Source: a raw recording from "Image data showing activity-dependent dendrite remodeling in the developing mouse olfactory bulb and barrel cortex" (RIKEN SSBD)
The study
The collection includes two-photon calcium movies of the olfactory bulb in the first postnatal week, when mitral cells prune their primary dendrites to a single glomerulus. Some pups are controls; in others, sensory neurons express tetanus toxin light chain (OSN-TeNT).

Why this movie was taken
It is one recording from a living P6 control pup without the toxin, with GCaMP6f (brighter when calcium rises) in mitral/tufted cells. Dendrites are imaged; the glomerular layer is inferred. The file name says spontaneous, but the archive lists it among odour trials, so stimulus status is not fully certain; no odour time is given. Whether the pup was awake is not recorded. Top: fluorescence in grey. Bottom: dF/F of the same field, black (0 or less) through purple and orange to pale yellow (1.3 or more), against a running 120 s median, blurred. The strip is 509 x 24 µm, too thin for whole glomeruli, enlarged to 0.663 µm per pixel. 565 frames, 0.531 s apart, each averaging 15 scans, cover 0 to 300 s. Motion, focus drift and bleaching are uncorrected; fine speckle is noise.

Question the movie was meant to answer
Does mitral/tufted calcium signal change during the recording in a control pup and, if so, where, when and how extensively?

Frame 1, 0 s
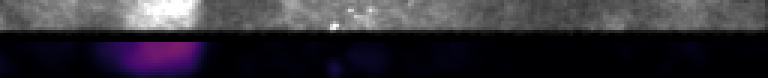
The strip crosses dendrites of mitral and tufted cells, the olfactory bulb's output neurons, probably in the glomerular layer. There, in the mature bulb, axons of sensory neurons sharing one odorant receptor converge on a glomerulus and release glutamate onto the apical tufts of its mitral and tufted cells. Those tufts also excite one another through glutamate spillover and gap junctions, while local interneurons restrain them. At P6 many mitral cells are still pruning surplus primary dendrites to keep one, and other work suggests that patterned activity helps select the winner. This control pup has sensory neurons able to release transmitter, so the recording asks how calcium behaves when that input is intact.

One group of dendrites is already active: GCaMP6f in a patch roughly 55 µm wide is much brighter than its surroundings, and its dF/F is about 0.4 to 0.5, so calcium is above its own running median rather than the patch simply holding more indicator. Its glomerulus-like width and abrupt edge on one side suggest tufts sharing a glomerulus, though the strip cuts it off. Dendrites elsewhere sit near baseline. The onset was missed, and neither an odour, spontaneous sensory input nor activity generated within the bulb can be singled out as the cause.

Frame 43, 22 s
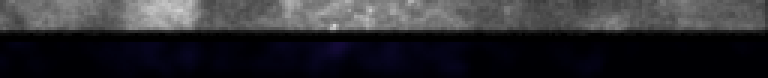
The same group of dendrites fires in repeated brief bursts, so its calcium comes in separate episodes rather than one lasting rise. The patch's dF/F falls from about 0.4 to near baseline within two seconds, returns briefly to 0.2 to 0.3 at 2 and 5 s, and flickers at up to 0.2 until 12 s. It then jumps to about 0.45 at 14 s, 0.4 at 16.5 s and 0.25 at 18.6 s, with baseline images in between, and is quiet again by 20 to 22 s. GCaMP6f usually decays within about a second, so each jump needs fresh calcium entry, and the two largest match the activity at 0 s.

Every episode keeps the same sharp border, which argues against whole-field motion and suits tufts sharing excitation within one glomerulus. A small process in the dim gap about 20 µm beyond that border brightens by nearly a third at 18 s while the patch is at baseline, so it is probably a separately active dendrite. Recurrence makes a single odour response less likely. Other work finds that spontaneous activity at P3 and later is glomerulus-specific, arises within the bulb and ignores the sniff cycle [PMC11873734]; that is a likely source here, though this movie cannot test it.

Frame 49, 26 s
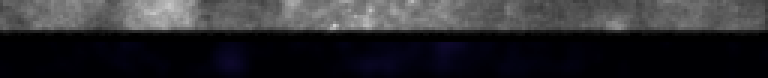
The same group of dendrites now fires a brief, strong calcium transient, about twice as large as its earlier bursts. Its dF/F jumps from near baseline to about 0.8 to 0.9 in one time point at 23 s, then is almost gone at the next. A short, synchronous burst of spikes, with calcium entering through voltage-gated channels and perhaps NMDA receptors, is a likely cause. The rapid fall is near the limit of GCaMP6f decay, so the burst was probably short, though one time point cannot show its true peak or shape.

The patch shows a weak elevation of at most about 0.2 around 24 to 25 s, perhaps residual firing, and is at baseline by 26 s. Its rise again stops at the sharp border. The small process about 20 µm beyond, however, brightens by about a third with the burst and stays 15 to 25% brighter until 26 s, outlasting the patch. It may share the trigger but keeps its own time course, so it probably belongs to another cell or glomerulus. More distant dendrites change little, which argues against a whole-field artefact. Whether sensory axons or the bulb's own circuit triggered the burst remains open.

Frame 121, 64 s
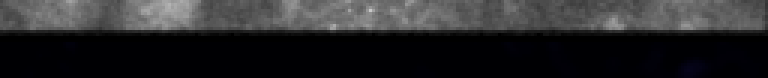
The dendritic group passes through a lull and then fires again in a short cluster near 60 s. After 26 s its dF/F makes only isolated, single-image rises of 0.1 to 0.2, at 28, 31, 38, 43 and 45 s, each gone by the next image, as expected of sparse firing. It is quiet from 46 to 54 s, then reaches about 0.35 at 55 s. At 59.6 and 60.6 s it jumps twice to about 0.5, with a fall to about 0.1 between, and smaller rises of 0.2 to 0.3 follow until it clears at 63 s. Because GCaMP6f clears in about a second, the two jumps need separate calcium entry, and the weaker rises suggest that firing tapered rather than stopped at once.

The weaker flank brightens with both jumps, while the sharp border again confines them. The small process beyond that border is back at baseline by 27 s and does not join at 60 s, so it is not simply coupled to this group. Dendrites about 100 µm beyond the border brighten by nearly a fifth for two images at 28 s, an isolated event that could be weak activity of other cells. Irregular timing fits spontaneous bursting, though fluctuating sensory input is not excluded.

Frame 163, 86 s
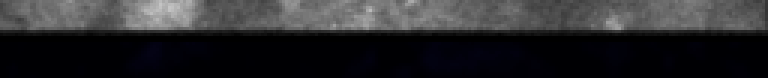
The same dendrites fire a series of moderate bursts, so this group keeps reactivating while its neighbours stay quiet. Their dF/F builds to about 0.35 at 69 s and is gone half a second later. It makes a small rise of about 0.2 at 71 s, jumps to 0.4 at 75.5 s, and after about 3 s near baseline reaches about 0.3 at 82 s, 0.35 at 84.6 s and 0.2 at 85.6 s, returning to baseline by 86 s. Each probably reflects a brief burst of mitral/tufted firing, and those from 82 s come only 1 to 3 s apart, so recovery between moderate bursts is quick.

The rises span the patch and stop at the sharp border, as expected if tufts in one glomerulus are recruited together. The strongest spot lies near the strip's edge at 69 and 84.6 s and about 10 µm farther from the border at 82 s, so the most active tufts may differ between episodes, though noise could contribute at this amplitude. Repeated activation weakens a single-odour explanation further, without itself separating sensory drive from bulb-generated bursting.

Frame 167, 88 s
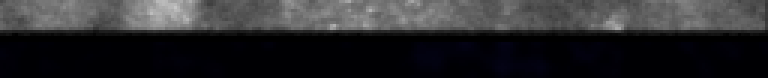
The same dendritic group fires another strong, brief calcium transient, a second event like the burst at 23 s and not a continuation of the weak rise at 82 s. GCaMP6f dF/F is at baseline until about 86.6 s, jumps to roughly 1.0 by the next sample, falls to about 0.3 half a second later and is gone by 88 s. Most calcium entry was therefore probably confined to a fraction of a second, with the fall largely reflecting clearance and indicator decay.

The patch lights up within one sample with no visible spread, so its tufts were probably recruited almost together, as glutamate spillover and gap junctions would allow. The signal is strongest in the core and weaker on the flank away from the sharp border, where tufts may be sparser or less active. Neighbours stay at baseline, so this remains a local event, whose trigger, sensory or bulb-generated, is still unresolved.

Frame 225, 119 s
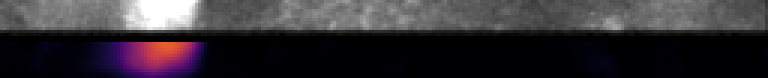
The same dendrites stay almost quiet for more than 20 s, then fire a series of bursts that ends in a strong one. GCaMP6f dF/F stays near baseline from 88 to 111 s apart from single-image rises of about 0.1 at 97 s and 0.2 at 106 s. It then jumps to about 0.45 at 112 s, 0.35 at 114 s and 0.35 at 117.6 s before reaching 0.8 to 0.85 at 119 s, close to the two strongest bursts so far. The signal returns to baseline or near it between all of these, so they are separate bursts, each needing fresh calcium entry, not one episode of mounting firing.

The signals at 114 and 119 s are strongest near the strip's edge, so the active tufts probably continue outside the imaged strip. At 119 s the weaker flank brightens most, while more distant dendrites stay near baseline. Stronger drive therefore seems to engage this probable glomerulus more fully without visibly recruiting others; the source of that drive remains unknown.

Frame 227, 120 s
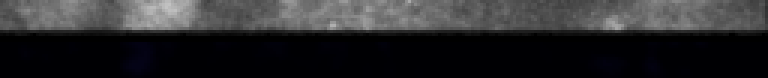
The dendritic group shuts off almost at once: the strong calcium signal at 119 s was a very short burst, not the start of a long plateau. GCaMP6f dF/F drops from about 0.85 to 0.1 or less by the next sample, and what is left in the core is then no stronger than the flicker elsewhere. So fast a fall means calcium entry had largely stopped by about 119 s, leaving extrusion, buffering and indicator unbinding to clear the signal. The dendrites still show their usual brightness between bursts in the same place, so they did not simply move out of focus.

Clearance this quick explains why bursts only 1 to 2 s apart can appear as fully separate events. Synchronous loss across the patch probably reflects the tufts' shared excitation ending together, perhaps helped by local inhibition, which is not imaged. Neighbouring dendrites remain at baseline, with no delayed recruitment.

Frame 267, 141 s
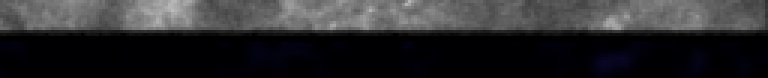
The dendritic group keeps firing after its burst at 119 s, then pauses for about 10 s and starts again. GCaMP6f dF/F makes brief rises of about 0.2 at 122 s and 0.25 at 125.5 s, then jumps to about 0.6 at 129 s, remains at 0.45 in the next image and is gone by the one after. From 130 to 140 s only flicker remains. A rise over two images then reaches about 0.5 at 141 s and has cleared by the latest image. The two-image burst at 129 s suggests slightly longer firing than the single-image burst at 119 s. Adaptation, local inhibition or simply a lull in input could explain the pause.

The bursts at 129 and 141 s stop at the sharp border. A compact structure about 280 µm beyond it, perhaps a soma or a thick dendrite, holds a weak dF/F near 0.1 through most of the interval, regardless of the bursts. Sparse firing of one cell is possible, but so persistent a signal in a small bright object could equally come from slight tissue movement or focus drift. It is too weak to count as a second active glomerulus.

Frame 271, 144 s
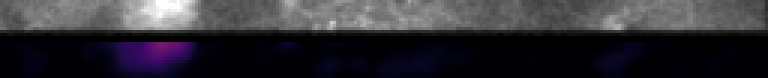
The dendritic group fires its strongest calcium event so far, little more than a second after a moderate burst. GCaMP6f is at baseline at 142 s, then within one sample dF/F passes the 1.3 ceiling across the patch. It is still saturated in the core at the next sample and falls to about 0.4 by 144 s. The true peak is hidden, but the cells probably fired a more intense or longer burst than at 23 or 87 s. Stronger input or wider recruitment of the tufts could explain it; a long rest is not needed, since the group had just fired.

The flank away from the sharp border more than doubles in brightness, through recruited tufts in or just outside the focal plane. The residual signal is strongest near that border and the strip's edge, where calcium entry may have been greatest or lasted longest. Dendrites on both sides also brighten by about 0.15 to 0.2 during the same two images, as far as roughly 100 µm beyond the border, and hardly at all beyond about 200 µm. That is several times the noise and follows the burst, so the strongest event probably recruits surrounding dendrites weakly, although out-of-focus fluorescence could contribute.

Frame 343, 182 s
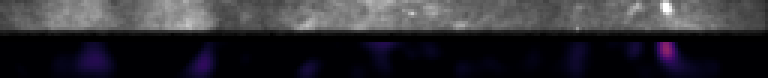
The dendritic group follows its large burst with another strong one and stays intermittently active, while the tissue begins to move. Its dF/F rebounds to about 0.9 near 145 s and decays over about 2 s, slower than earlier bursts, so firing probably tapered. After a rise of 0.25 at 148 s it is at or near baseline from 149 to 157 s, then fires moderate bursts of about 0.4 at 157 s, 0.3 at 159 s and 0.35 at 164 s.

A slower signal appears from about 158 s and is better explained by tissue moving than by newly active cells. The sharp border of the probable glomerulus and the edge of the dimmer patch beside it both shift about 8 µm the same way, and dF/F persists along those advancing edges, where brighter dendrites now cover formerly dark pixels. Brief jumps to 0.35 to 0.45 at 173, 178 and 181 s ride on this and fade within an image or two, so they are probably real bursts.

The compact structure noted at 141 s leaves the strip by 163 s, and other small bright ones, probably somata or thick dendrites, enter from the strip's edge at about 169 s. The brightest holds roughly 0.5 to 0.6 dF/F from 176 s; sustained firing cannot be excluded, but its arrival alone could explain this. Such drift makes movement the likelier cause of the weak signal noted at 141 s.

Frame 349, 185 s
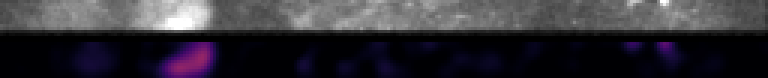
The dendritic group fires another very large burst, matching the one at about 143 s. GCaMP6f dF/F rises within one sample at about 184 s, passing the 1.3 ceiling over most of the roughly 55 µm patch. It stays saturated at the next sample, especially near the sharp border, and falls to about 0.5 by 185 s. A weaker, one-sample rise about 2 s earlier had already cleared, so the large burst needed fresh calcium entry, probably from near-synchronous firing. That rise could be a failed attempt at full recruitment or an unrelated weak event.

The flank away from the sharp border reaches about 0.3 to 0.4, again through partly recruited or out-of-focus tufts. About 90 µm beyond that border, a thin oblique dendrite brightens by roughly 0.2 during the same two samples, then fades, and dendrites on both sides nearer the patch gain about 0.1. Dendrites in much the same places brightened during the burst near 143 s, so chance movement is a poor explanation; their cells may be weakly recruited by the largest bursts. The bright object that drifted in does not follow the burst, and its signal shrinks as it shifts toward the strip's edge, which supports movement.

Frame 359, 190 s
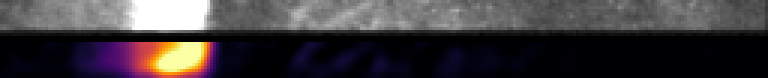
The same dendritic group switches off, then fires two very large bursts about 2 s apart, so strong events can now follow within about 6 s of the last one. GCaMP6f dF/F falls from 0.5 to flicker by 186 s and stays there until just before 188 s. It then jumps to about 1.1, is still about 0.75 half a second later and falls to about 0.1. After rising to about 0.4 it passes the 1.3 ceiling at 190 s. So short an interval means strong bursts do not need a long pause to rebuild, which makes recovery from adaptation unlikely to set their size. A smaller burst again precedes a larger one, as near 182 s, perhaps because the circuit stays excitable or its input comes in clusters.

At 190 s the rise extends roughly 25 to 35 µm beyond the weaker flank but hardly past the sharp border. That asymmetry favours recruited or out-of-focus tufts on the flank. The oblique dendrite noted at 185 s gains only about 0.1 with these bursts, less than at 184 s, so any link to this group is weak. The drifting bright object fades from the strip without following either burst.

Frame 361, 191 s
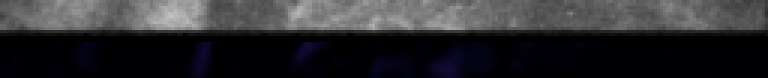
The dendritic group ends its third very large burst within about a second, so this event was brief despite its strength. GCaMP6f dF/F falls from above the 1.3 ceiling to about 0.3 to 0.35 in the next sample, then to baseline across the core. The bursts near 143 and 184 s stayed saturated for two samples, so firing here probably stopped sooner, leaving extrusion, buffering and indicator unbinding to clear the calcium. Local inhibition or the end of shared excitation could have stopped it.

The weaker flank clears first, while the last signal remains in the core and along the sharp border. Those tufts may have fired longer, or simply have had a higher, hidden peak to decay from. The thin trace of about 0.1 left at that border, like the faint streaks among more distant dendrites, fits the earlier tissue drift better than continued firing. No other group is recruited as the burst ends.

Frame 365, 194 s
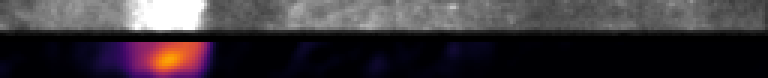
The dendritic group re-excites itself, or is re-excited, almost immediately, with two more strong bursts. GCaMP6f is at baseline at 191 s, passes the 1.3 ceiling in the core at about 192 s, falls to roughly 0.6 and then to baseline around 193 s, and returns to about 1.0 by 194 s. Because calcium clears completely in between, these are separate bursts, each needing fresh entry. With the events near 188.5 and 190 s, they form a cluster at roughly 2 s intervals, so recovery between bursts can be fast. Recurring sensory volleys or bursts regenerated by the tufts' shared excitation could both do this; sampling is too coarse to establish a rhythm or link it to breathing.

The weaker flank joins again, more at 192 s than at 194 s, so recruitment there appears to scale with burst strength. Beyond the sharp border, faint streaks persist even while the group is silent, which favours drift over co-activation.

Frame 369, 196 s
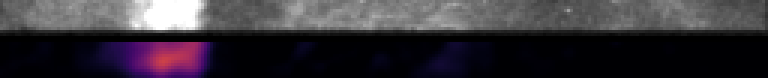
The dendritic group ends its 194 s burst and starts another, extending the run of bursts roughly 2 s apart. GCaMP6f dF/F falls from about 1.0 to 0.4 and reaches baseline near 195 s, then returns to roughly 0.5 and 0.7 in the next two samples. The silent sample between shows calcium clearing fully, so the new rise needs fresh entry.

This rise builds over two samples, whereas most strong bursts jumped within one. The cells may be firing for longer or being recruited less synchronously, although a burst starting late in the first sample would look similar. Signals at 190, 192, 194 and now 196 s tend to get smaller, which could reflect synaptic depression, accumulating inhibition or weakening input; this burst may not yet have peaked.

The core leads and the weaker flank joins modestly, again stopping at the sharp border. Faint streaks in distant dendrites persist through the silent sample, so they do not follow the burst.

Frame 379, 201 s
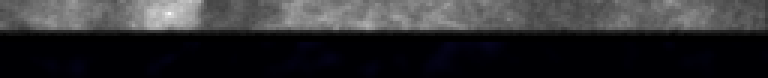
The dendritic group ends its 196 s burst and fires three more in quick succession before falling quiet. GCaMP6f dF/F drops to baseline at 196.3 s, then peaks near 0.9 at 197 s and declines over a second to about 0.3. Before that has cleared it returns to roughly 0.85 at 198.4 s, falls to baseline within one image, jumps to about 0.7 at 199.5 s and fades through about 0.2 to reach baseline by 201 s. Each rebound needs fresh calcium entry, so what could pass for a prolonged discharge is a train of bursts 1 to 2 s apart. The 197 s peak nearly matches that at 194 s, which weakens the earlier suggestion of progressive depression or accumulating inhibition.

As the last burst wanes, the remaining signal concentrates along the sharp border and strip edge, so tufts there probably fire longest. That border is back at baseline by 201 s, so drift alone is an unlikely cause. The weaker flank joins each peak, while streaks in distant dendrites persist independently. Fading excitation or local inhibition could end each burst.

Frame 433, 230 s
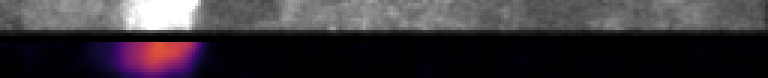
The dendritic group tapers from its run of bursts into weaker, intermittent firing, then fires a strong burst again. GCaMP6f dF/F rises once more to about 0.4 near 202 s, and after that makes brief rises of about 0.2 at 207 and 214 s and 0.25 to 0.3 at 222, 223 and 224.5 s. At 230 s it jumps to about 0.75 to 0.8. The strong signal needs fresh entry, probably from another synchronous burst. The patch's fluorescence between these rises also stays higher than in the pause around 135 s, by more than its neighbours changed. Some cells may therefore keep firing between bursts, though focus drift could contribute, and the running baseline would hide such steady activity.

At 230 s the core is strongest toward the strip's edge and the weaker flank joins, while the sharp border again confines the rise. Distant dendrites show no matching increase, and their faint streaks have nearly vanished, which fits drift being absorbed into the running baseline. Local inhibition, synaptic depression or reduced input could explain the weaker period. Spontaneous bursting within the bulb, known at this age [PMC11873734], would account for the pattern, but sensory triggers are not excluded.

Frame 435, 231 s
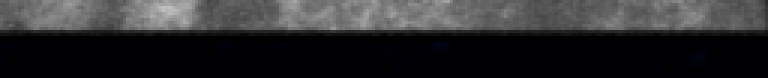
The dendritic group shuts off within about a second, so the strong signal at 230 s was a brief burst or the end of one, not the start of sustained activity. GCaMP6f dF/F falls from roughly 0.8 to less than 0.1 in the next sample, leaving only a faint trace in the core, and is at baseline by 231 s. This repeats the abrupt ending at 119 to 120 s and contrasts with the slower decline near 199 s. Calcium entry had probably stopped before or early in the first dim sample, leaving extrusion, buffering and indicator unbinding to clear the signal.

The patch keeps its resting brightness and sharp border, so these dendrites did not move out of view. The flank and core go quiet together, as expected if shared excitation collapses or local inhibition ends it. No other dendrites activate in its wake. One second is too short to tell whether another run of bursts will follow.

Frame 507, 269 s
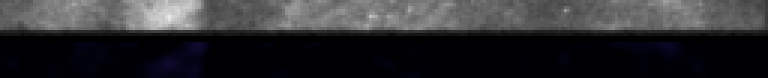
The dendritic group fires weakly for almost 20 s, then produces another cluster of strong bursts around 250 s. GCaMP6f dF/F reaches about 0.2 at 232 s and 0.3 at 240 s and is near baseline from 241 to 247 s. After two rises of about 0.35 and 0.3 at 248 and 249.5 s, it jumps to about 0.9 at 250.5 s, 0.65 at 251.6 s and 0.55 at 255 s, dropping by half or more between. It then stays below about 0.15 until brief rises of 0.2 to 0.3 at 266.5 to 269 s. Strong bursting therefore comes in clusters with weaker periods between, as if excitability or input waxes and wanes over tens of seconds.

The small process about 20 µm beyond the sharp border, active at 18 and 23 to 26 s, brightens again by about a quarter at 240 s and stays 5 to 20% brighter until about 246 s. The patch is mostly at baseline then, and the process hardly responds to the burst at 250.5 s, so the two are driven at least partly separately. Dendrites farther beyond that border gain less than 0.1 with that burst. The border shifts by a few micrometres late on, so the faint edge signal at 269 s is partly suspect.

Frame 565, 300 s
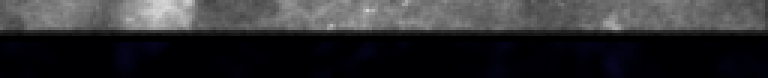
The dendritic group keeps firing brief, mostly weak bursts to the end, and its fluorescence between them sinks back to its lowest levels. GCaMP6f dF/F reaches about 0.3 at 271 s, 0.25 at 272 and 275.5 s, 0.2 at 281 s and 0.3 at 294 s, then about 0.5 at 299 s, each falling sharply by the next image. Near 277, 285 and 291 s the patch is as dim as in the lull at 30 to 45 s, whereas between bursts from 200 to 230 s it stayed clearly brighter. Neighbouring dendrites change less and the sharp border shifts only slightly, so part of that earlier glow was probably calcium from ongoing firing that has now waned. Less sensory input, stronger local inhibition or lower excitability could each reduce it; small focus changes may add to it.

The dF/F map cannot show these dips, because values below the running median are black, and frequent firing can raise the median itself.

A compact object about 280 µm beyond the border re-enters at the strip's edge as tissue shifts, so its faint signal probably reflects movement. Through 300 s, strong bursting stays within one probable glomerulus, roughly a tenth of the strip; only a small neighbouring process shows clear activity of its own. The trigger remains unresolved.

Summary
Mitral and tufted cells extend dendritic tufts into glomeruli, where sensory axons excite them. Tufts there can share excitation through glutamate spillover and gap junctions, and local interneurons limit it. In this P6 control pup, one dendritic group about 55 µm wide, probably part of one glomerulus, fired brief calcium bursts repeatedly from 0 to 300 s.

About 55 rises reached a dF/F of 0.25 or more. Moderate ones (about 0.3 to 0.6) were scattered throughout, for example at 14, 60, 75, 112, 129 and 141 s. Strong bursts came at 23, 87, 119, 145, 230 and 250 s, and the largest near 143 s, 184 s and in a cluster from 188 to 202 s, most of which passed or approached the display ceiling. Weak to moderate bursts continued to 299 s. Most cleared within one to two images, suggesting brief, near-synchronous firing. The longest lulls, around 46-54, 88-111 and 130-140 s, held at most weak rises.

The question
The movie answers this partly. Mitral/tufted calcium clearly changes: one group, roughly a tenth of the strip, rises and falls repeatedly. The 0 and 196 s frames show it active, stopping at a sharp border, and the 88 s frame shows its dF/F back at baseline. A small process about 20 µm beyond that border had weaker activity of its own at 18, 23-26 and 238-246 s. During the bursts near 143 and 184 s, surrounding dendrites brightened by about 0.1 to 0.2. No other group fired strongly; the bright object at 182 s arrived with tissue drift.

All 565 images are distinct, about two per second, so the timing of bursts is good to about half a second but their firing pattern is not resolved. The running median hides steady firing, drift disturbs edges from about 158 to 200 s, and the thin strip cuts off glomeruli. The trigger is not shown. Other work finds that spontaneous activity at P3 and later is glomerulus-specific, arises within the bulb through glutamate spillover, and continues with the nostril closed [PMC11873734]. An unstimulated P3 recording in the same archive shows similar one-second transients in several patches. Both favour bulb-generated bursting, but one control pup cannot show what sensory input contributes.

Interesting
1. *Nine bursts followed one another from 188 to 202 s, 1 to 2 s apart, and a shorter cluster came at 248-255 s.* Regenerative tuft excitation or recurring sensory volleys could cause this. I am confident of the clusters but not of a rhythm. Faster imaging with respiration recorded, in control and OSN-TeNT pups, would test it.

2. *The weaker flank and, in the largest bursts, dendrites up to about 100 µm away brightened too.* Stronger drive may recruit more tufts and weakly engage neighbours, but out-of-focus fluorescence could mimic this. I am confident of the pattern, less of the cause. Sparse labelling and volumetric imaging could separate them.

3. *The small process beyond the border was active both with the group (23 s) and without it (18 s, 241-246 s).* It may be a dendrite of another cell or glomerulus, which would matter if differing activity helps decide which dendrites survive. I am confident it is active, not of what it is. Tracing it to its soma in a volume stack would tell.

